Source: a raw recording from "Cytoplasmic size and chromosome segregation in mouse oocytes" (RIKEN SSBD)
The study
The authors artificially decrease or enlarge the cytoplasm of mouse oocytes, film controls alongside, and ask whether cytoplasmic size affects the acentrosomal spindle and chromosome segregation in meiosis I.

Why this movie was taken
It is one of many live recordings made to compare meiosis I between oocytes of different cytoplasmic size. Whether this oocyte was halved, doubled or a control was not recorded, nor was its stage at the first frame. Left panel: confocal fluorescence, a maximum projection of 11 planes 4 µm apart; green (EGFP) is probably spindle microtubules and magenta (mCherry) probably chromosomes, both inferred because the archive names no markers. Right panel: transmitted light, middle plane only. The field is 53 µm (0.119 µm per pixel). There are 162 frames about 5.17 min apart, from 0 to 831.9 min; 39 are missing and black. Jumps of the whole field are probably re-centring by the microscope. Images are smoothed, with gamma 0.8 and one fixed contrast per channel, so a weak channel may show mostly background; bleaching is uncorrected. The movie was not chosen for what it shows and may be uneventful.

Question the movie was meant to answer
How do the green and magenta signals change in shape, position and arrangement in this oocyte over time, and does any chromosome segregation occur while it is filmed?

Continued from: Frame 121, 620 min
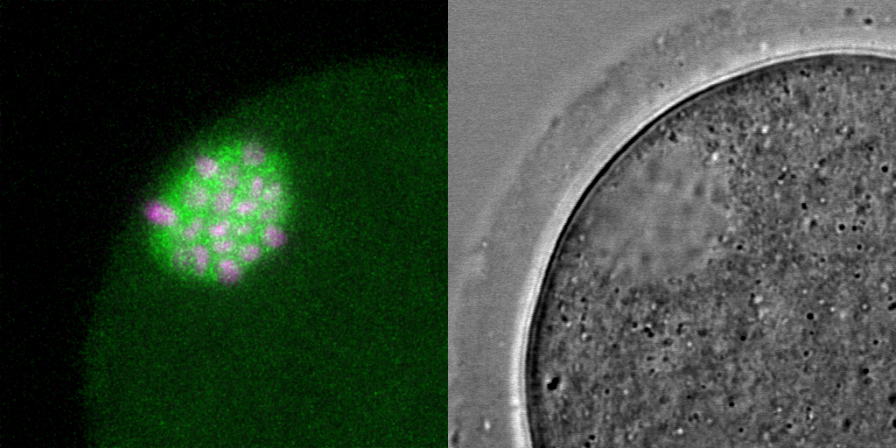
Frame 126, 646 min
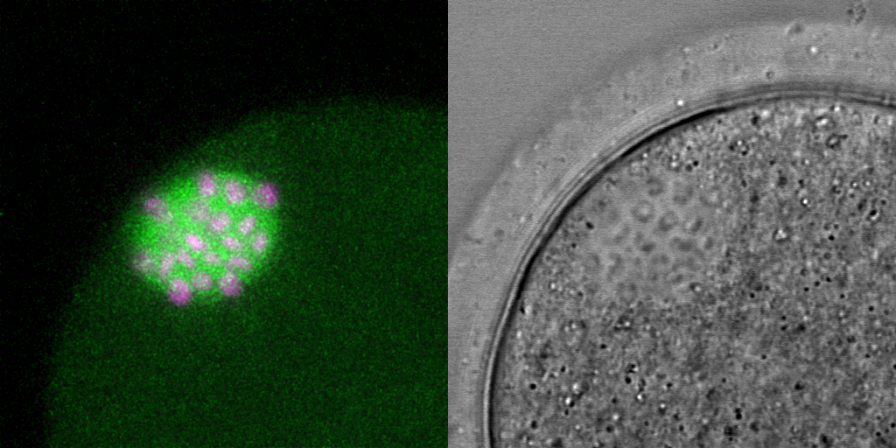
The oocyte still holds its bivalents in a metaphase I plate, about 10 h after envelope breakdown, while the spindle turns about 30° around its pole-to-pole axis, in the opposite direction to the small turn at 615-620 min. The rim bivalents move the same way through successive frames and central neighbours stay together, so the plate turns as one body. The spindle's place around the cell shifts by only a few degrees, so intracellular forces, probably actin-based, are a better fit than rolling of the oocyte. A reversal also suggests that these forces fluctuate instead of driving the spindle steadily one way.

Transmitted light supports a single layer: by 646 min many bivalents appear together as small rings, the view expected along the axis of joined homologs. The fluorescence shows roughly 18-20 bodies, but a small separation along this axis could still escape.

The cortical bivalent dims and settles about 1 µm inward, mostly against the microtubules, through tilt or better alignment. Several other rim bivalents also show little overlying microtubule signal, so its exposure at 615-620 min may have reflected its place at the spindle surface more than detachment. The cause of the prolonged metaphase remains unknown.

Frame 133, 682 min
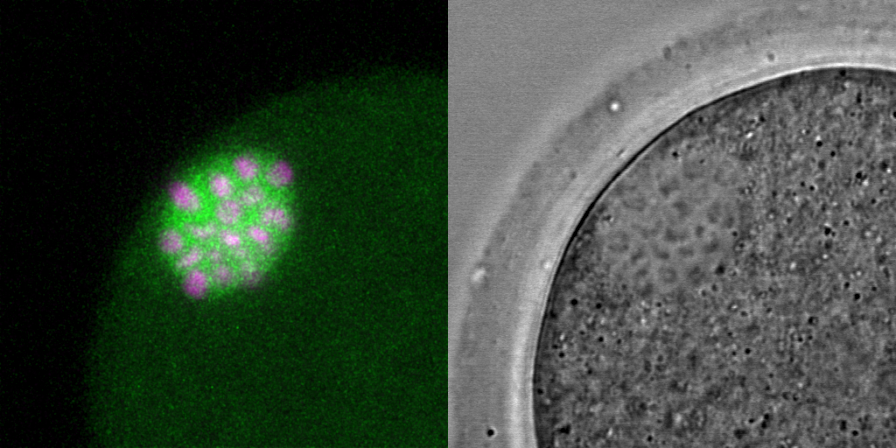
The oocyte still holds its bivalents together in metaphase I, nearly 11 h after envelope breakdown, while its spindle keeps twisting back and forth around its own axis. It drifts on by about 10° until 661 min, swings back by about 20° between 667 and 677 min, then forward again by about 10° by 682 min, so the rim bivalents end close to where they began. The bright central body stays with its neighbours, and the disc remains about 16-18 µm wide beside the same cortex. Bivalents held by their microtubule attachments would turn together like this when fluctuating forces, perhaps from actin or cytoplasmic flow, act on the whole spindle.

Individual rim bivalents dim and brighten: the cortical one is prominent again by 677-682 min while one facing the interior fades, probably through rocking. In transmitted light, the bivalents invert contrast by 661 min and back by 682 min. At 661 min the cortex looks unchanged, so the plate probably shifted slightly in depth within the cell, although refocusing contributes later.

Roughly 18-20 bodies remain, and no polar body is visible; early separation along the viewing axis could still be missed.

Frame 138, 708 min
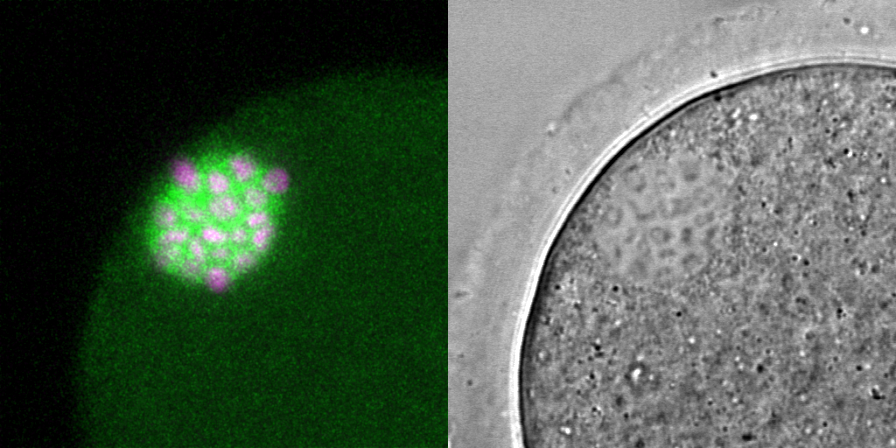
The oocyte still holds its bivalents in one spread metaphase I plate, about 11 h after envelope breakdown, while its spindle rocks and then turns by roughly 20° around its own axis. At 687 min several bivalents on the cortex-facing side and lower rim fade together, then return by 692 min, when about 19-20 bodies can be counted. Such a coordinated change fits part of the plate tilting in depth better than individual chromosomes detaching. The turn comes mostly between 692 and 708 min; the bivalents move together and the central ones keep their neighbours.

By 708 min three rim bivalents extend beyond most microtubule signal: the cortical one, one along the rim from it, and one facing the interior. They are probably attached at the spindle's surface and exposed by tilt, but unstable attachments remain possible.

The disc averages about 16 µm across beside the cortex. Many bivalents form rings in the single transmitted-light plane at 708 min, supporting one layer of joined homologs, although refocusing sharpens them. No polar body is visible, and a small separation along the viewing axis could still be hidden.

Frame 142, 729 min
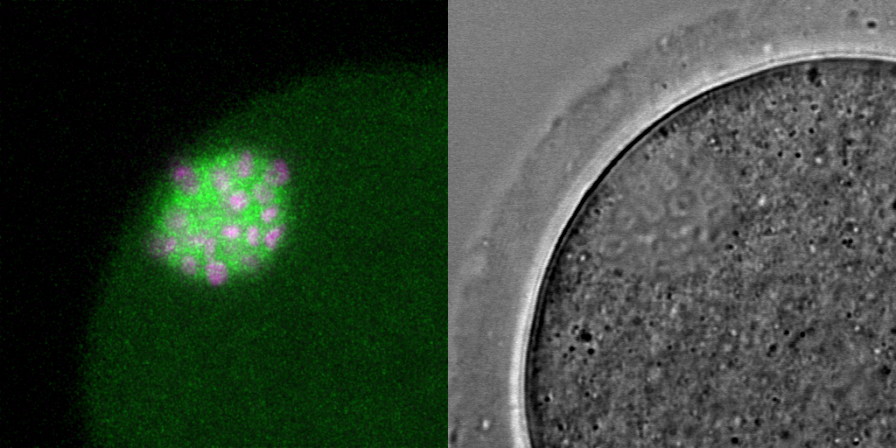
The oocyte still holds its bivalents in one metaphase I plate, about 11.5 h after envelope breakdown, while the spindle rocks slightly and stays beside the same cortex. The central bivalents keep their neighbours, and the disc stays about 16 µm wide with no consistent turn around its own axis. At 718 min several bivalents look elongated and the interior-facing rim one fades. By 729 min that one is distinct again and most others look rounder, while several on one side of the disc are dim. This fits a plate tilting in depth better than chromosomes rearranging.

The three rim bivalents exposed at 708 min keep their places, with microtubule signal partly overlapping each. Their persistence favours stable positions at the spindle surface over detachment, although it cannot show whether both kinetochores are correctly attached.

No polar body or paired chromosome sets are visible. Refocusing weakens the single-plane evidence at 729 min, so a small separation along the viewing axis remains possible. The cause of the delay is still unknown.

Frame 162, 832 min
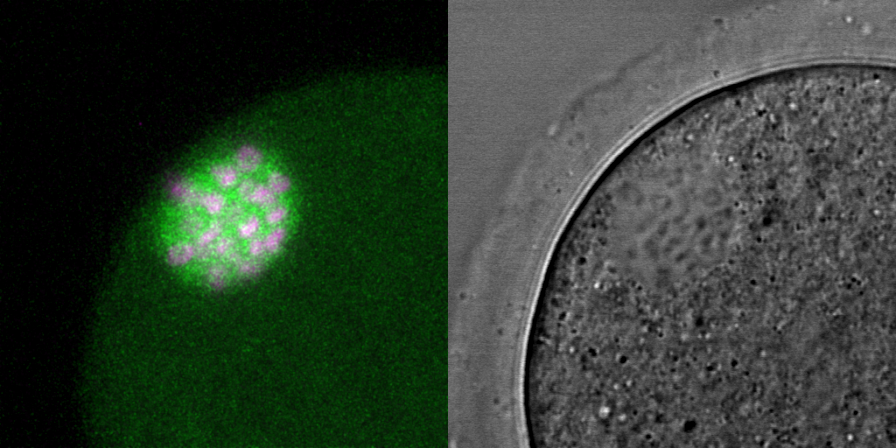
The oocyte ends the recording still in metaphase I, about 13 h after envelope breakdown, with no visible homolog segregation or polar body. Central and rim bivalents largely keep their neighbours, and the microtubule disc stays slightly oval, about 18 by 15 µm, beside the same cortex. Groups of rim bivalents fade at 765 and 796 min and return, which fits spindle rocking. The cortical bivalent stands mostly outside the microtubule signal from 739 to 822 min, apart from a weaker spell at 749-754 min, then dims; its attachments remain uncertain.

A small separation along the viewing axis could hide, but anaphase normally proceeds to a polar body within an hour or so, whereas this layout has lasted over 6 h. In a large series of isolated mouse oocytes, polar body release followed breakdown by about 7.6 h (PMC10239409), and one other oocyte in this dataset separated its homologs about 7 h after breakdown. APC/C activation therefore probably failed or was blocked, through checkpoint signalling, poor competence or imaging stress.

The visible arc suggests a cell about 71-76 µm across, well above the roughly 61 µm expected after halving a 76 µm oocyte, so this one is probably of normal size.

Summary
A mouse oocyte must dismantle its nucleus, build a spindle without centrosomes, attach its 20 bivalents to both poles, and then let APC/C release the homologs. This oocyte completed the earlier steps but not the release. It began in prophase I, with chromatin ringing the nucleolus, and broke down its nuclear envelope between 31 and 41 min. Microtubules formed a ball around the clumped chromosomes by 72 min and stretched into an elongated spindle, up to 34 µm long by 150 min, while the chromosomes resolved into separate bivalents. Between 98 and 202 min the spindle moved from about 25 to 13 µm beneath the cortex and shortened to about 28 µm. Most bivalents gathered at the equator between 186 and 227 min, although some still lay off the plate at 357-419 min. The spindle turned repeatedly: it was oblique at 258 min, side-on with a metaphase plate at 341-377 min, and viewed mostly along its axis from 450 min. About 20 bodies then largely kept their neighbours to 832 min, despite rocking and twisting. No anaphase or polar body appeared about 13 h after envelope breakdown.

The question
The movie answers the first part clearly and the second only partly. The probable microtubule marker went from diffuse, to a ball, to a two-sided spindle, while the chromosome marker went from nucleolar ring and clumps to condensed bivalents and a plate (0, 41-98, 202, 357 and 377 min). No segregation was seen. The views along the axis at 450, 646 and 832 min show one layer of about 18-20 bodies and no polar body, and the same layout lasted for hours. Depth is collapsed, so a small separation along the axis cannot be excluded, and missing frames hide brief movements. Two other oocytes of the dataset did part their homologs, about 7 and 8.5 h after breakdown, and the two sets are obvious. The cell measures about 71-76 µm, which fits an oocyte of normal size, but without a known treatment this single cell cannot show an effect of cytoplasmic size.

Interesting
1. The oocyte stayed in metaphase far beyond normal timing (about 7.6 h from breakdown to polar body in one large series, PMC10239409), with some rim bivalents repeatedly exposed outside most microtubule signal (543-620 and 739-822 min). Checkpoint signalling from poor attachments is possible, as are low competence and light damage; DNA damage can hold the checkpoint on in meiosis I without measurable loss of kinetochore fibres or tension (PMC5665484). The delay is near certain but its cause is unknown. Imaging MAD2 and securin, adding an MPS1 inhibitor and lowering the light dose would separate these.

2. The spindle twisted back and forth around its own axis beside the same cortex: about 18° at 568-574 min, 30° at 620-646 min, 20° back at 667-677 min and nearly 20° forward at 692-708 min. Actin or cytoplasmic flow may drive it. I am fairly sure of the twisting but not of the force. Cytochalasin, granule tracking and a marked bivalent would test this.

3. The spindle approached the cortex side-on, mostly at 98-202 min and well before a tight plate formed, then crept to about 9 µm from it. Relocation without a leading pole is likely; rolling is less so, because the cell's section in the plane did not widen, though it could contribute. Whole-cell 3D imaging with cortical and pole markers would decide.

